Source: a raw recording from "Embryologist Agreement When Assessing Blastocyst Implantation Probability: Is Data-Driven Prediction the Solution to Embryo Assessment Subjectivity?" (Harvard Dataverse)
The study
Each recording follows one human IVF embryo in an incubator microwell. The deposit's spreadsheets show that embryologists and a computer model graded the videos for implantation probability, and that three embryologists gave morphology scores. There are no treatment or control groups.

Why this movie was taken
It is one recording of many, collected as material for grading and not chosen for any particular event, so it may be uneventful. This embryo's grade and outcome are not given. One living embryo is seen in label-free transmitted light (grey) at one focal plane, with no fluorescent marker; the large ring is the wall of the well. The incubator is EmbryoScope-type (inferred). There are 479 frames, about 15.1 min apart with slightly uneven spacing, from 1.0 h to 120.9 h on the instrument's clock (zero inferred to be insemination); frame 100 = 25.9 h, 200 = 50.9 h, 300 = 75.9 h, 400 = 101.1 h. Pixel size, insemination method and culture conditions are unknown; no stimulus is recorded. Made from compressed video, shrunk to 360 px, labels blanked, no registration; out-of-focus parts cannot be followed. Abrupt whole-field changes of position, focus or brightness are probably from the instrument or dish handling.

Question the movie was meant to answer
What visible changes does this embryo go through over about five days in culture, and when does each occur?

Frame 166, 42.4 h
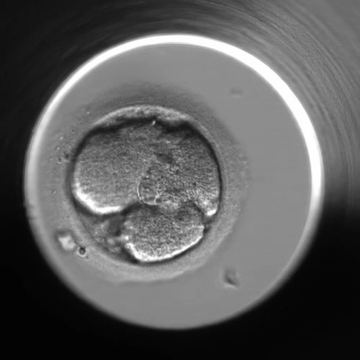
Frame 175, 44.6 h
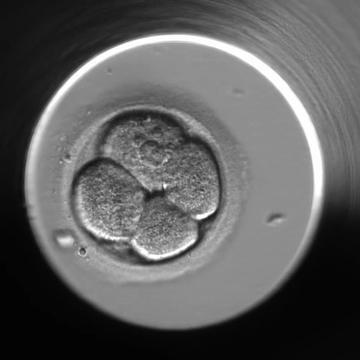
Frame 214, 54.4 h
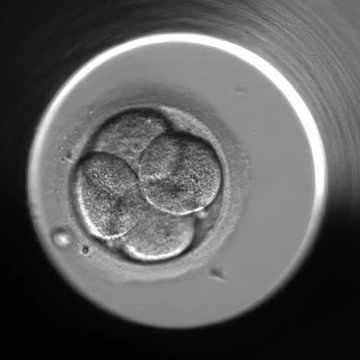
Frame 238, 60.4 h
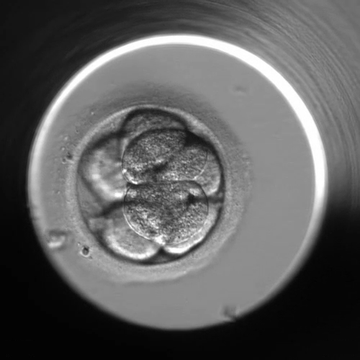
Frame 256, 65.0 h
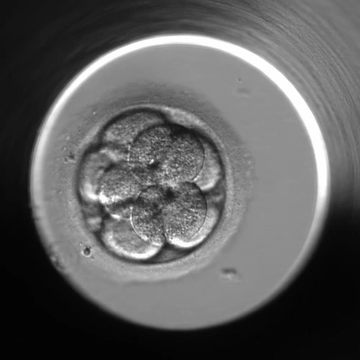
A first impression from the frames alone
The slower two-cell sister seems to found a slower lineage, and the lag widens in the next round. Frames: the sister away from the outer debris divides at about 41.4 h and gives the lower and right-hand cells. The debris-side sister divides at about 42.6 h and gives the upper and debris-side cells. In the third round the right-hand cell separates by about 56.4 h and the lower cell probably by 56.9 h, whereas the upper and debris-side cells divide only around 59.4 h. The lag therefore grows from about 1.2 h to about 2.5 h or more. Inference: a phase offset inherited unchanged would keep the lag constant, so the two lineages probably differ in cycle length, perhaps through unequal maternal cargo, DNA replication stress or chromosome content. Established knowledge: asynchronous cleavage is common in human embryos. The notes report asynchrony but do not trace it by sister lineage.

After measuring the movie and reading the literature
Slower two-cell sister's descendants fall further behind
In this one human embryo the second cell of the two-cell stage divided about 1.25 hours after its sister, and its two daughters then divided on average about 2.5 hours after the sister's daughters; earlier studies already describe such an inherited order of division, and this embryo alone does not show that a slower cell cycle was inherited.

The timing reported by the first reader is present in this embryo. The zygote splits at about 28.2 h. The two-cell sister away from the debris divides at 41.3 h into the right and lower cells; the debris-side sister divides at 42.5 h into the left and upper cells. These four cells can be followed to the third round, where the right cell divides at 56.3 h, the lower at 56.8 h, the upper at 58.5 h and the left at 59.5 h. The upper cell therefore divides about an hour earlier than first stated. The lag rises from 1.25 to 2.50 h, and plausible reading error leaves growth of 0.69-1.83 h.

The inference that a slower cycle was inherited is not shown by this embryo. Given the scatter between sister cells (0.5-2.2 h in four embryos), chance gives growth this large about 7% of the time. The obvious further test, the fourth round, could not be done because cells overlap. Cause is untested: the size comparison failed, and ploidy, cargo and replication stress are invisible here.

Three other movies agree in direction, 3 of 3. Their support is limited. The clearest, LNCG_640, has growth that includes zero; QCFV_894 is fragmented and OTPI_1203 overlaps, so their parentage is uncertain. Growth that is both well traced and beyond reading error is thus 1 of 4. All readings were mine, by eye and unblinded.

The single focal plane could hide or delay a furrow, chiefly in the upper cell. To abolish the growth, the two slow divisions would have to average about five frames earlier; the upper and left cells still look whole then. Nothing was averaged or projected, and 15-min sampling and video compression are too small to produce it. The excerpt ends at eight cells, so later convergence is not excluded.

The pattern is known in kind. Doronin and colleagues traced genealogy in 101 embryos; their Table 3 means imply a lag growing from 0.85 to 1.53 h (my arithmetic), though the MM class and two small subgroups go the other way in the third cycle. Zernicki-Glover and colleagues state, citing Junyent 2024, that daughters of the first divider also tend to divide first. I could not open Junyent's paper or the source paper; the record mentions no lineage timing.

What remains is one well-timed example of a known hierarchy. Equal delays per round occur only here, 1 of 4, and I give that idea little weight.

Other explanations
1. Independent variation in third-cycle length on top of an inherited phase offset (about 30% for this embryo). For: growth 1.25 h against a null SD of 0.86 h; such variation widens the lag half the time; LNCG_640 is compatible with no growth. Against: same direction in 4 of 4 and in published means. The pooled p (0.0007; 0.002 without this embryo) assumes a normal null, four unblinded embryos and two uncertain lineages, so I do not rely on it. 2. Misassigned parentage or a hidden earlier division in this embryo (about 5%). For: one focal plane, upper cell out of focus. Against: the upper and left outlines stay whole until f230 and f234. 3. A special ploidy, replication-stress or cargo defect in the slow lineage: untested and not needed to explain the timing; it is a possible cause of the first account or of chance variation, so no separate probability. 4. Larger sister divides first (PMC11151110): untested here.

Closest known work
Nearest: PMC5081708 (Doronin 2016; opened; figures not viewed): 101 human embryos, 15-min time-lapse, genealogy to 16 cells, 68 without abnormalities. Same: cycle length by two-cell parent; inequality of sister cycles structures the division periods; 1:1 and 2:2 are usually the extreme dividers at the four-cell stage. Differs: growth of the between-lineage lag is not stated, but Table 3 means imply it (0.85 to 1.53 h), taking '1' as the shorter-cycle sister (Fig. 3 caption). Against: MM class (13 embryos) -0.15 h in the third cycle; in Table 4, EM group 2 (5 embryos) about -1.35 h and ME group 2 (5 embryos) about -0.15 h by the same averaging. PMC11151110 (Zernicki-Glover 2024; opened): larger blastomere first in 57 of 83; states, citing Junyent 2024, that daughters of the first divider tend to divide first at the 4- and 8-cell stages. Differs: no lag across rounds. Junyent 2024 not opened. PMC7571684 (Otsuki 2020; passages opened): division order and ICM fate. PMC6823873 (abstract only): s2, s3, cc3, not by lineage. What is left as new: only the time course in this one embryo.

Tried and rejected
Ellipse fits for sister size: the fit missed part of the left cell, so areas were discarded. Fourth round: eight cells overlap and leave focus, so parentage could not be assigned. Frame differencing: finds division windows, not cells. Pooled p value: computed, but rejected as evidence because annotation was unblinded and two lineages are uncertain.

